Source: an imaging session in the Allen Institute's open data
# In deep visual cortex of a stop-and-go mouse, gaze sets which cells respond and running doubles their activity

This mouse had no task to do, and it spent the hour sprinting and stopping. It made 331 runs, typically 4.6 s long and separated by pauses of 1.5 s. Its eye moved too, sitting in one position during most running and off to one side during rest. Some pauses left the eye in place and some runs displaced it, so the effects of legs and gaze can be partly pulled apart.

At first sight, running raises the activity of the excitatory neurons recorded here only modestly, changes which pictures they prefer, and suppresses a minority of them. The change in preferences, and much of the suppression, turn out to follow the eye. Running itself roughly doubles activity and leaves preferences largely intact. An eye movement also partly renews the response to an old picture, which matters for a circuit that helps the animal detect changes.

## The circuit and the experiment

Primary visual cortex holds a map of the retina. Each excitatory neuron responds to structure in a small patch of that map, and its response weakens when the same input repeats. Local inhibitory cells and long-range arousal signals adjust how strongly it responds.

The Allen Institute imaged 254 excitatory neurons in one plane, 375 µm deep, in a 144-day-old male mouse. That depth is near the border of layer 4, which receives the main thalamic input, and layer 5, a major output layer. The cells carried the calcium indicator GCaMP6f and were sampled 31 times a second. "Activity" below means the summed size of their calcium events, a proxy that favours bursts of spikes. Glow from surrounding nerve fibres can inflate it, so some results also give a stricter value with that glow more fully removed.

The mouse had been trained to lick when a repeating picture changed. On this day the spout was withdrawn, and the eight pictures came from a set it had seen in only one earlier session. Each flash lasted 0.25 s and was followed by 0.5 s of grey. The hour held 4,609 flashes, 358 changes and 194 omitted flashes. Five minutes of grey came before and after, and ten back-to-back showings of a 30 s film ended the session.

The basic picture code was sparse and selective. Population activity rose about 0.1 s after flash onset and peaked at 0.16 s. Of the 254 cells, 242 distinguished the pictures better than chance. Yet the median selective cell produced an event on only 13% of flashes of its best picture, and a typical flash activated 11 cells. Together the cells identified the picture on 90% of held-out flashes, where chance is 12.5%.

## 1. Starting to run lifts activity, and the eye sets how high

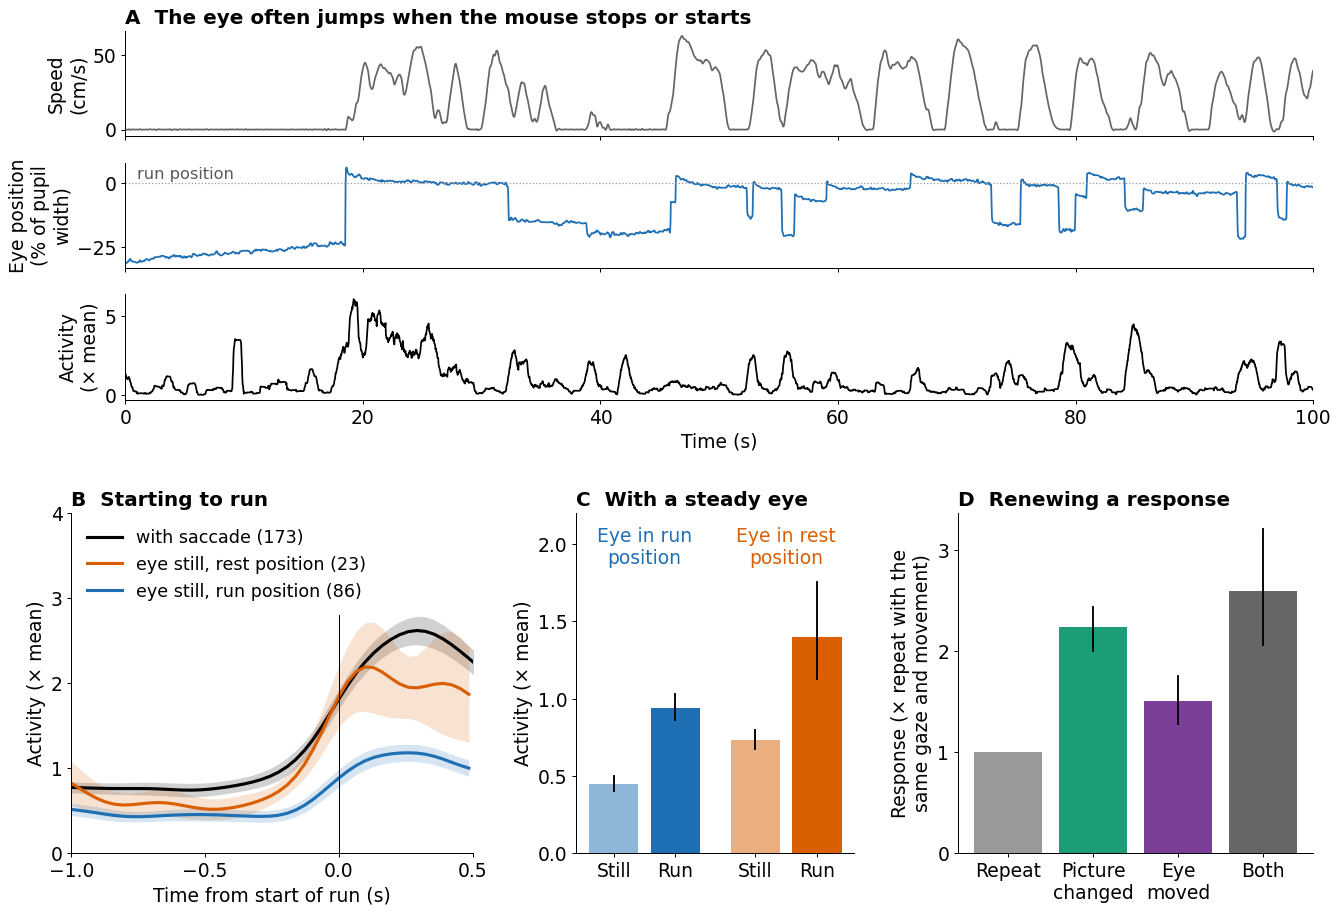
The eye made 696 rapid horizontal jumps, or saccades, during the hour, many of them as the mouse started or stopped (panel A). It was in the "run position" on 82% of flashes during running, but on only 5% once the mouse had rested for more than 4 s. The "rest position" was a broader range, centred about a fifth of a pupil width away.

When a run began with a saccade, activity in the first half second rose from 0.8 to 2.5 times the average for those pictures (panel B). The burst did not need the saccade. In 23 runs that began with the eye still in the rest position, activity rose from 0.6 to 1.9. In 86 that began with it still in the run position, activity rose from 0.4 to only 1.0. The stricter values reached were 1.8, 1.4 and 0.9. Every kind of start thus multiplied activity two- to threefold, from different baselines.

The baselines differed because the two views were not equally effective. With a steady eye, the cells were about 1.6 times more active in the rest position than in the run position, and running doubled their activity in both (panel C; only 35 flashes combined running with a steady rest position). The run view may hold less of what these cells like, or they may be more adapted to it, since the eye spent about 60% of the hour there.

Saccades also raised activity without a run. It reached 1.9 times average after saccades made as the mouse stopped, and 2.0 times after the 29 made while it sat still. Nearly all of these went toward the rest position. Over the hour, saccades in that direction were followed by 2.5 times average activity, and those in the other by only 1.3. Activity reliably rose after saccades in 156 cells (71 with the stricter measure) and fell in few.

Even on the blank grey screen, activity rose 1.9-fold after 79 saccades, although many coincided with a start or stop. Other work shows that the pulvinar, a higher thalamic nucleus, sends mouse visual cortex a saccade signal that survives silencing of the retina (Miura and Scanziani, 2022, Nature). Saccade-responsive excitatory cells are also more common in deep layers (King and colleagues, 2023, eNeuro). Such an input may contribute here, although the screen's edges still move across the retina when the screen is blank.

## 2. A shift of gaze renews the response, though less than a change of picture

The cells adapted within one repetition. Across all changes, the first flash of a different picture evoked 1.8 times the activity of late repeats, and the second flash only 1.2 times. Repetition reliably weakened 112 cells and strengthened one, although far fewer passed with the stricter measure. The drop was the same in running and stillness, and it needed no reward. Earlier work on this task found that depressing synapses account well for such adaptation, and proposed that they hold the memory of the previous picture (Hu and colleagues, 2021, PLoS Computational Biology).

A memory of that kind should be tied to the retina, and so should be disturbed when the eye moves. Compared with all repeats seen with a steady eye, a changed picture evoked a 2.4-fold initial response, and an unchanged picture just after a gaze shift a 2.2-fold response. But gaze shifts usually came with body movement, and half landed on the more effective view. Against repeats with the same gaze and movement, a change gave 2.2-fold and a gaze shift 1.5-fold (panel D; 95% intervals 2.0–2.4 and 1.3–1.7; stricter values 1.3 and 1.2). In a still mouse the shift came closer, at nearly 2-fold. The renewed response still carried the picture's identity, readable on 95% of those flashes, and it faded over the next two flashes.

With all these influences acting together, total activity could hardly tell a change in the world from a movement of the eye. It separated them with a score of 0.53, where 0.5 is chance and 1 is perfect. The pattern across cells did better, at 0.78. A downstream area that simply watched for a surge would be misled by the mouse's own movements.

The likely mechanism is that a shifted image falls on rested synapses. With gaze and movement matched, a shift to a fresh view gave about 1.6-fold in either direction, whereas a quick return to the run position gave only 1.25-fold. A shift combined with a real change gave 2.6-fold on 40 flashes, not clearly more than the change alone, as expected if both reach rested synapses. The fit is imperfect, since the rarer quick returns to the rest position still gave 1.5-fold.

## 3. Picture preferences follow gaze more than locomotion

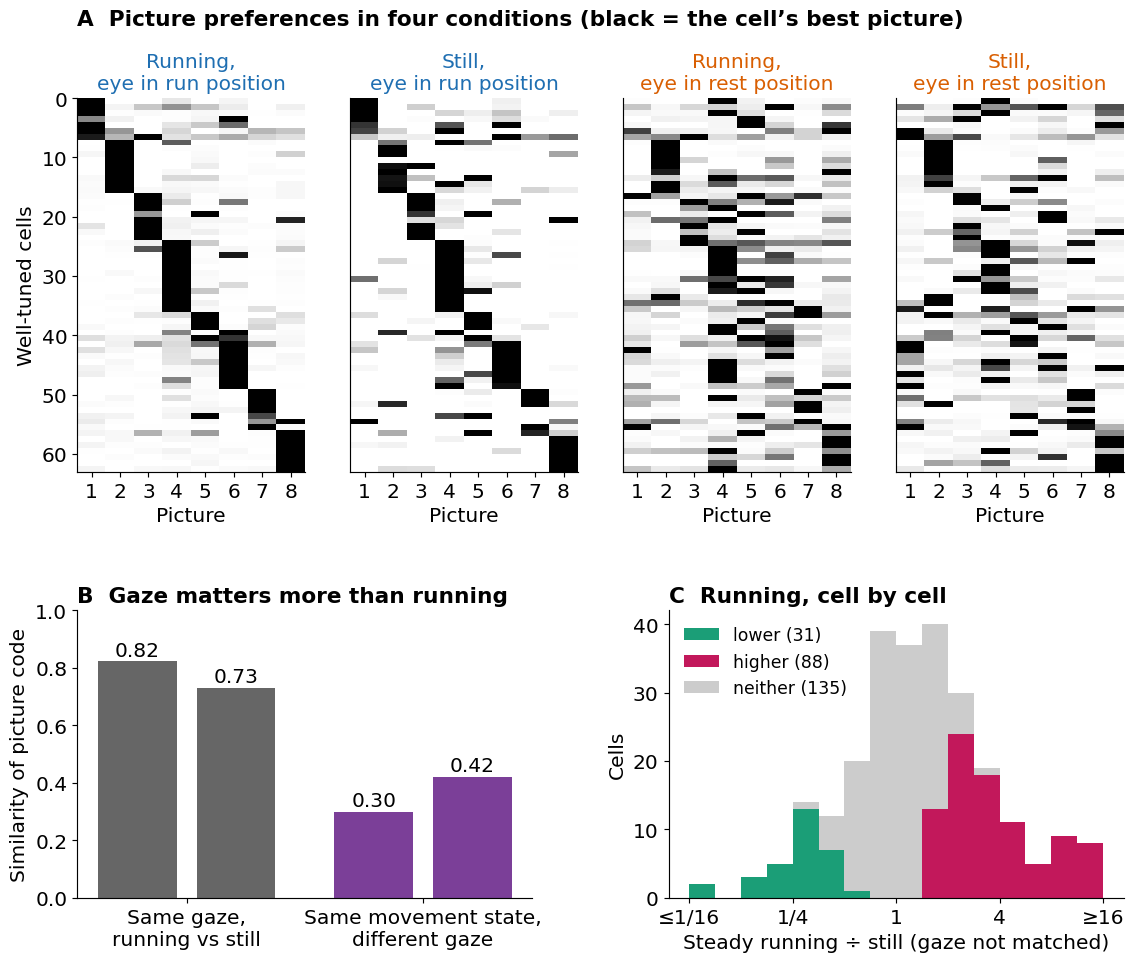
The population's picture code looked very different in running and at rest. With the eye in its usual position for each, similarity between the two was 0.28, on a noise-corrected scale where 1 means the same pattern of responses and 0 means an unrelated one.

Most of that difference came with gaze (panels A and B). With the eye in the same position, running and stillness gave similar codes: 0.82 in the run position and 0.73 in the rest position. With the same movement state but different gaze, similarity fell to 0.30 during running and 0.42 during stillness. In the still mouse, resemblance to the running code fell steadily as the eye lay further away, from about 0.8 to 0.2. Matching pupil size, time since the last run or small shifts of the brain did not remove the gaze effect, and it appeared in both halves of the hour.

Single cells showed the same ordering. About 63 cells were well tuned during running, and 91% of them kept their best picture on other running trials. During pauses with unchanged gaze, 66% kept it. During running with displaced gaze, only 38% did, from a similar number of flashes. A readout trained on the running code was right on 95% of running flashes. It fell to 74% in pauses with the same gaze, 70% in running with the other gaze, and 42% when both differed. The resting code was different but still informative, since a readout trained on it reached 79%.

The probable reason is simple. When the eye turns, another part of the photograph lands in each cell's receptive field. A cell's "favourite picture" would then be a favourite local pattern, with little tolerance for its displacement. The gap between 0.82 and 1 mostly reflects running amplifying some cells more than others.

## 4. Running amplifies, and much of its apparent suppression is gaze

Steady running, at least 3 s into a run and faster than 20 cm/s, raised activity to 1.4 times the still level. The increase was uneven in time: 1.1-fold during the initial response to the picture and 1.75-fold in the grey gap after it. Pictures were read correctly on 95% of flashes in steady running and 79% in stillness.

That comparison understates running, because the running mouse looked at the less effective view. With gaze matched, running raised population activity 2.2-fold. This was not merely a dip after stopping. With the eye in the run position, activity was about as low after more than 4 s of rest (0.51 times average) as in the first 2 s (0.44).

Running reliably enhanced 88 cells and suppressed 31 (panel C), and these differences held across the two halves of the hour (rank correlation 0.66). The two groups were not mirror images. Of the 88 enhanced cells, 86 remained more active in running when gaze was matched. About half of the suppressed cells reversed and became more active in running. Within short pauses alone, the suppressed group's initial response was about five times larger with the eye in the rest position than in the run position. Many of these cells seem to lose their preferred view when the mouse runs, while others may be truly suppressed.

Activity also followed arousal without running. In a still mouse with a still eye, flashes during pupil dilation evoked 1.9 times the activity of flashes during constriction (stricter value 1.7), although small fidgets may contribute. Pupil size itself predicted almost nothing across the hour. Elsewhere, rapid dilation has been tied to noradrenaline in cortex, and the sustained dilation of running to acetylcholine (Reimer and colleagues, 2016, Nature Communications). Those inputs are plausible causes here. Simple relief from inhibition is an incomplete account, since running also excites the main inhibitory classes during vision (Pakan and colleagues, 2016, eLife).

## 5. About one selective cell in five peaks after the picture has gone

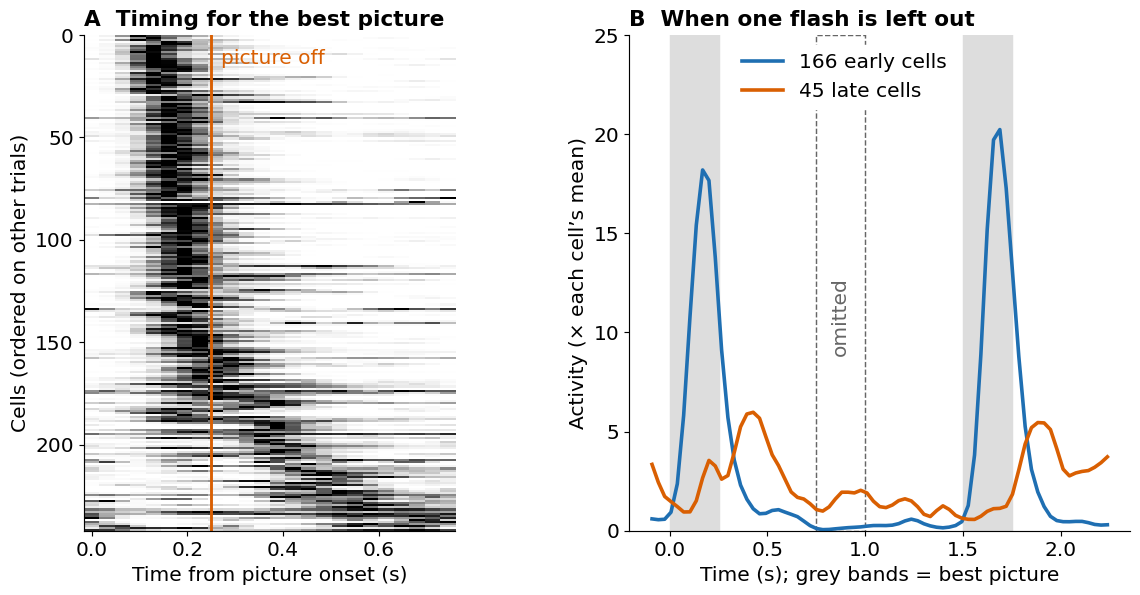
Most selective cells, 166 of 242, consistently peaked early, at a median of 0.19 s after onset. Another 45 consistently peaked in the grey gap, at a median of 0.45 s (panel A). That is 0.20 s after the picture disappeared, almost the same delay that early cells showed after it appeared, although the late peaks were far more scattered, mostly between 0.36 and 0.64 s. The late cells were picture-selective, and seven of the eight pictures had late cells that preferred them. Saccades did not create them, as 42 of the 45 stayed late on flashes with no eye movement.

Omitted flashes show that the late cells were answering the last picture and not anticipating the next. When their best picture failed to appear, their usual peak failed too, and activity at that moment fell to about a quarter of normal (panel B). No cell, early or late, reliably increased its activity for an omission. That contrasts with VIP inhibitory cells, which ramp up during omissions in this task (Garrett and colleagues, 2020, eLife).

Picture identity faded quickly. It could be read on 30% of trials in the last quarter second of the gap, and on 20% during an omitted flash, only just above chance. These cells therefore hold little lasting trace of the picture in their calcium events.

The late cells are probably offset responders, driven when the return to grey reverses local contrast, or rebounding from inhibition. With only one flash duration, a response to offset cannot be separated from a slow response to onset. They were unevenly spread, making up 6% of selective cells in one third of the field and about 24% elsewhere. A plane tilted across a layer border could produce this, but that is speculation.

## 6. Response strengths drift within the hour, even with gaze held fixed

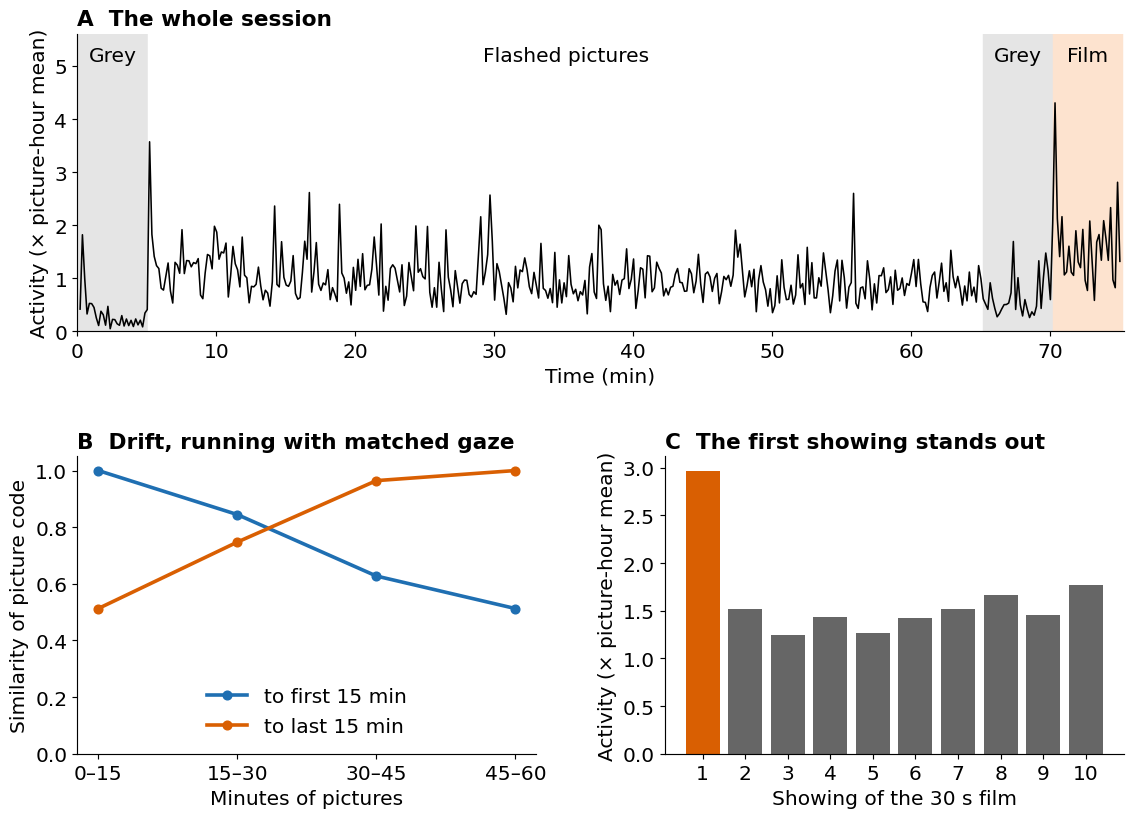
Pooled over all behaviour, the best-tuned cells looked fairly stable: 82% kept their best picture from the first half hour to the second, against 94% between trials within the first half. The population as a whole moved further. During running with matched gaze, similarity to the first 15 minutes fell to 0.85, 0.63 and 0.51 in the following quarters (panel B). The last two quarters were nearly identical, at 0.96, so the code was settling.

What changed was mainly how strongly each cell responded, and not what it preferred. With each cell's overall level factored out, the first and last quarters had a similarity of about 0.9. Total activity fell by about a third, and the loss was unequal. The median cell kept about 40% of its early activity, while roughly a quarter of cells held steady or grew. Which cells gained and which lost was reproducible on separate trials.

Habituation to pictures that were still fairly new would fit a change that is fast at first and then slows. There are two serious rivals. The pupil during running widened by 11% over the hour, and changing behavioural state is known to mimic drift (Sadeh and Clopath, 2022, eLife). The tissue also crept sideways by nearly a cell's width, likewise fast and then slowly, and any accompanying shift of focus would strengthen some cells' signals and weaken others. Fluorescence dimmed by 10%, and changes in a cell's resting brightness weakly predicted changes in its response (rank correlation 0.28). However, even the cells with the steadiest brightness drifted, ending at 0.53. This session cannot show that the drift is learning.

## 7. Beginnings drive the circuit hard, and grey is busier afterwards

In the first 5 s of pictures, activity was five times the hour's average, and it returned to about average within a minute (panel A). The end of the pictures produced no comparable burst. The film's first showing evoked twice the activity of the other nine (panel C; stricter value 1.8), although the mouse ran faster in the second showing and its pupil was about the same. The excess fell from threefold in the opening 5 s to almost nothing by the end of that showing. Both beginnings followed five minutes of grey, so general adaptation to contrast could explain them without any memory of particular scenes.

The film drove 189 cells reliably, and it reshuffled which cells were busiest. A cell's activity during pictures predicted its activity in the film only weakly (rank correlation 0.30, against 0.75 between the two halves of the picture hour). The strong film response also shows that the late decline in picture responses did not reflect a tissue that could no longer respond.

Unexpectedly, the same grey screen supported more activity after the pictures than before them. The difference was 1.7-fold over the whole periods, and 2.3-fold without the busy first half minute of the session. It held in both stillness and running, and with the stricter measure. Leaving out that opening, 73 cells had no detected event in the first grey period, and only 22 in the second. An hour of stimulation may leave the circuit more excitable. But the mouse ran through most of the first period and rested through most of the second, and a brief pause is not the same state as a long rest.

## What this session adds

In this patch of cortex, gaze largely decided which cells a picture reached, recent history decided how fresh their input was, and running and rising arousal scaled the result. Because this mouse tied its gaze to its running, those influences could easily be mistaken for one another. The evidence is correlational and comes from one plane in one animal, without measured receptive fields. It makes a testable prediction: shifting the picture on the screen by the size of the eye movement should reproduce most of the change in preferences and briefly renew the response, while running should double activity wherever the picture lies.

